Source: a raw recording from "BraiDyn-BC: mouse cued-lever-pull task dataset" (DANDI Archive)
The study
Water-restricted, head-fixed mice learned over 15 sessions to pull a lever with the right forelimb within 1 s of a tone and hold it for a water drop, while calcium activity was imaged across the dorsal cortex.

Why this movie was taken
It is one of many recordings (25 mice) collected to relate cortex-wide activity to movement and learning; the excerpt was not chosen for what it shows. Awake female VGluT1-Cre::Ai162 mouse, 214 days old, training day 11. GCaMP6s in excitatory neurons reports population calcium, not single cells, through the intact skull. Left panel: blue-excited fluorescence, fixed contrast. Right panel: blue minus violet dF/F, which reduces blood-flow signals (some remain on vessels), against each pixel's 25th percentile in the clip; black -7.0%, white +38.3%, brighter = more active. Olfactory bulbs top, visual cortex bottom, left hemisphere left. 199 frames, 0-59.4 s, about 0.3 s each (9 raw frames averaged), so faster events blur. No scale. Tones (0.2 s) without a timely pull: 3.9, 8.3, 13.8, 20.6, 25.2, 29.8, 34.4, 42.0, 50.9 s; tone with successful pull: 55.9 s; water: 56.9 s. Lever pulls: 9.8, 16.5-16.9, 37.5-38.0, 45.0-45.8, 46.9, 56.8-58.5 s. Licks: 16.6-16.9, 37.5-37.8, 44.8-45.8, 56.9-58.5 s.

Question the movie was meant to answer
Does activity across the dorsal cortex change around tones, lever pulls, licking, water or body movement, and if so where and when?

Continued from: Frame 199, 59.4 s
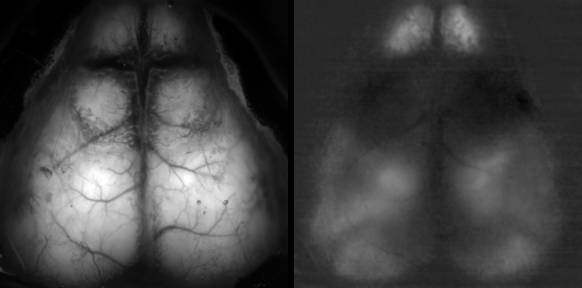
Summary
Excitatory neurons in motor, sensory and association areas fire together through cortical, callosal and thalamic links, and GCaMP6s reports their pooled calcium. Throughout the minute the cortex switched between mostly bilateral states. Frontal motor and lateral somatosensory cortex fired in brief bursts (9.0-9.3, 12.0-12.3, 25.2, 41.4, 51.6 s), many followed by troughs that mainly reflect reduced firing; violet-excited fluorescence suggests a smaller blood contribution, clearest after 34.8 s. Many states changed while the mouse was nearly still (26-34 s). Near-global bursts at 33.9-34.2 and 36.0-36.3 s, separated by a deep trough, also recruited posterior areas. In other states, medial somatosensory and posterior cortex were active while frontolateral cortex was low (18.3, 59.4 s), and the olfactory bulbs were often strong. Around the pulls with licking, sensorimotor cortex was broadly active, and activity later moved backward. Body movement explains the medial somatosensory part best; whisker and face movement, breathing and arousal were not measured.

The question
Partly. Activity changes around pulls with licking: frontolateral cortex rises 1.5 s before the 16.5 s pull, 0.6 s before the 45.0 s pull and 2.2 s before the rewarded 56.8 s pull, but only with the lever at 37.5 s. Far-lateral cortex is strong during the acts, medial somatosensory cortex peaks later, and frontal cortex then falls while medial and posterior areas persist (18.3, 38.7, 59.1 s). The 9.8 s pull without licks fell on a declining burst, and the 46.9 s pull had no frontal burst. Body movement on the load sensor goes with medial, probably hindlimb and trunk, somatosensory activity (correlation 0.73 over 2 s averages here, 0.59-0.85 in three other recordings) but not with frontal activity (0.07). No consistent tone response appears: rises after tones in frontal cortex are no larger than at shifted times, and bursts also occur without tones (12.0, 33.9, 36.0 s). Lateral somatosensory cortex rises somewhat more than chance after tones, mostly through three trials (8.3, 25.2, 50.9 s), and two other recordings of this mouse do not repeat it. Pulling, licking and the single water delivery overlap, so their effects cannot be separated, and 0.3 s averaging hides exact order.

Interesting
1. The olfactory bulbs often oppose frontal cortex: bright at 18.3 and 35.1 s, dark at 36.0 and 55.8 s. The correlation is moderate (-0.39) and similar in two other recordings of this mouse (-0.37, -0.35), but absent in one other mouse, and there are exceptions (both active at 12.0 s). Breathing or sniffing may change with cortical state. I am fairly sure of the pattern in this mouse and unsure of the cause. Record breathing, check motion and blood correction, and test more mice.

2. Near-global bursts 2.1 s apart (33.9, 36.0 s) bracket a deep trough with no logged pull or lick, almost no body movement and no clear brain shift. They could reflect spontaneous alternation of cortical state, small face movements or abnormal synchrony; in some GCaMP6 lines large brief epileptiform events recur at about 0.1-0.5 Hz (PMC5604087), and this slow sensor and 0.3 s averaging cannot exclude them. Similar wide rises occur in other recordings, including another mouse. The bursts are clear, their cause is not. Add pupil and face video, electrical recording and calcium-independent fluorescence controls.

3. Lateral visual patches lag or dip while neighbouring cortex is active (36.0, 36.6 s), with another dip at 52.2 s. Visual areas may be suppressed selectively, or blood correction may be imperfect. My confidence is low to moderate. Map visual areas, repeat in darkness and compare both excitation channels.

